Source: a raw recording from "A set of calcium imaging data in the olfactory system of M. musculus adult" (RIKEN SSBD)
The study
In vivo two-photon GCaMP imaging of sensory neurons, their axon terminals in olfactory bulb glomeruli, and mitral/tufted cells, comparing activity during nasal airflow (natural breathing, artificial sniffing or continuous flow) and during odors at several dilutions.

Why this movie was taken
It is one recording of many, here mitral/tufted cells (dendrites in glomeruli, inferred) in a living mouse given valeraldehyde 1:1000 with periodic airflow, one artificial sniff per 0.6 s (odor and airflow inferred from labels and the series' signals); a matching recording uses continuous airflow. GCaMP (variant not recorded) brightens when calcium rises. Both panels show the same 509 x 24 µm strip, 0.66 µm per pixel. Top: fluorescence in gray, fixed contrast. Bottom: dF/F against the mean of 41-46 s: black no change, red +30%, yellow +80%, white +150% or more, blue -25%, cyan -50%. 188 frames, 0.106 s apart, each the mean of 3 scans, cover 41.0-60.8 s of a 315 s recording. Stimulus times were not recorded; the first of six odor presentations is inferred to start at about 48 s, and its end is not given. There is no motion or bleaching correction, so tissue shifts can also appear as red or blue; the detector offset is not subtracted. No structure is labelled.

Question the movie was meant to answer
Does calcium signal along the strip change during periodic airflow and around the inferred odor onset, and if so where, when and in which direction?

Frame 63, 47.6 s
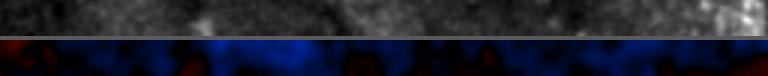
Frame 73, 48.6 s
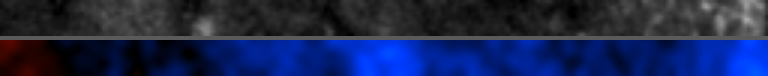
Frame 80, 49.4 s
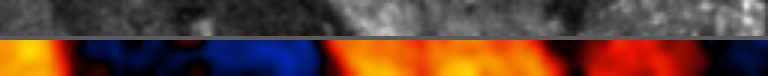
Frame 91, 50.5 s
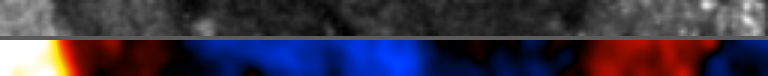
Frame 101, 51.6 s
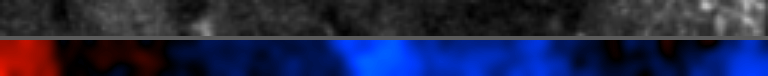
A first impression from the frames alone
One glomerulus builds up over successive odor sniffs while its neighbours fade. Frames: dim-end tufts peak at about 65, 140 and 150% on three sniffs and still show a shoulder near 80% at 51.0 s. Mid-strip falls from about 70 to 40% over its two peaks and is about 20% below its mean at 50.5 s, when the dim end is at its maximum. Opposite trends under the same odor pulse are not explained by a rising or falling odor concentration alone. Inference: sensory terminals may adapt or be presynaptically inhibited differently, or strong early glomeruli may feed inhibition onto the others while the dim end facilitates or is disinhibited.

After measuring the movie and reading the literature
One glomerulus grows then lingers after others stop
In two recordings of the same strip of a mouse's olfactory bulb, one spot answered the second pulse of a brief odor about twice as strongly as the first and answered a third, while three other odor-excited areas weakened and then stopped; why is untested.

The deciding tests could not be run: no odor trace, dose series, sensory-terminal movie or further presentations were available. What follows is a repeatable pattern in one strip, with an untested cause.

Each glomerulus collects input from one receptor type, so neighbours can report the same odor differently. In 2 of 2 recordings, one presentation each, the dim-end glomerulus answers the second pulse about twice as strongly as the first: peaks of 56, 105, 111 with artificial sniffs and 93, 211, 199 with continuous airflow. It alone gives a third response. Three of three other strongly excited domains have none, in both recordings.

The reader's "build-up over successive sniffs" is narrower than stated. It is one step, then a plateau; estimated drive even declines slightly from pulse 2 to 3. The fading half depends on the measure. Raw peaks of the late domain, and of all three domains in continuous airflow, hardly change from pulse 1 to 2. After allowing for indicator decay and airflow, drive falls by 26-68% in all three domains and both movies, then disappears. The nearest neighbour is too noisy to count.

Imaging faults are unlikely. Shift is about one pixel or less, no frame repeats, the dim end is unclipped in the main movie and its halves agree. Averaging three scans could reduce a brief peak by up to 17%, which makes the small peak differences insecure but not a doubling. Some other domains clip in the continuous movie. The excerpt shows one of six presentations, so repeatability across them is unknown.

The reader argued that a changing odor concentration alone cannot give opposite trends. That assumes every glomerulus responds more to more odor. A preprint reports that sensitive mitral/tufted glomeruli often respond less at high concentration (PMC11908152). A falling odor tail could then weaken and silence less sensitive domains while freeing a sensitive one. The dim end's early start, short first response and long tail fit, and I put this at about 50%. Against it, the dim end's lead nearly vanishes on the second sniff in the periodic movie, its doubling is large beside the small change in the others' raw peaks, and mid-strip falls below its airflow level. Facilitation or release from inhibition remains a serious rival at about one in three.

Neighbouring glomeruli that facilitate or adapt over successive inhalations are already published, with closely correlated calcium (PMC8059884). What is left is a single example in which the first to respond is the one that grows. The source paper was not found in the open collection, and may itself plot this trace.

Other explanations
1. Sniff-to-sniff facilitation or disinhibition of the dim end, with adaptation or lateral inhibition elsewhere (the reader's view): about 0.33. For: drive more than doubles from pulse 1 to 2 at the dim end while it falls in the others; mid-strip and neighbour are suppressed afterwards. Against: no further growth from pulse 2 to 3. Not separable from the leading explanation with these movies.
2. Offset or rebound response: about 0.07. For: the third response comes as the others end. Against: the dim end leads on pulse 1 and its second response accompanies theirs.
3. Different odor arrival or deposition across the nose by receptor zone: about 0.07. Not testable.
4. Artefact: about 0.03. Averaging three scans can lower a brief peak to 0.83-0.97 of its true height depending on phase (simulation). That makes 105 vs 111 and the 0-7% differences insecure, but cannot make a twofold step or abolish a third response in three domains.

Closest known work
NEAREST, PMC8059884 (opened by passages): glutamate onto mitral/tufted dendrites shows facilitating, adapting and suppressive changes over successive odor inhalations, differing between glomeruli for the same odor, and the pattern index correlates with calcium (r = 0.87 and 0.90). Its awake-mouse caption describes the most sensitive glomerulus adapting more at high concentration while others facilitate. Same: opposite sniff-by-sniff trends side by side. Different: glutamate plus calcium, 2-4 s odors, other odorants. Left as new: only that here the first glomerulus to respond is the one that grows, for valeraldehyde, in one strip.
PMC11908152 (preprint, opened by passages): sensitive mitral/tufted glomeruli are often non-monotonic with concentration; no sniff-by-sniff comparison in the passages read.
PMC6397952 (opened by passages): a subset of mitral/tufted cells signals concentration rises or falls between sniffs; cell spikes, not glomeruli.
PMC6597857, PMC8127944, PMC4585128 (openings of abstracts only): single inhalations, plume dynamics, habituation; less close.

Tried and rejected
- Motion: static bright patch shifts at most 0.7-1.1 px laterally. Repeated frames: none.
- Clipping: 0% in the dim end of the main movie. Edge effect: its two halves agree.
- Airflow rhythm: removed by a sinusoid fit and nearly absent in the continuous movie; the step remains.
- Three-scan averaging: up to 17% peak loss, too small for the main result.
- Build-up from pulse 2 to 3: rejected as a consistent effect.
- My earlier view that the late domain does not fade: holds for raw peak and integral only; drive falls 26-30% at decay 3.
- My earlier view that the dim end's lead is constant: true in continuous airflow, false in periodic.
- My earlier view that the nearest neighbour also grows: opposite in the second movie; withdrawn.

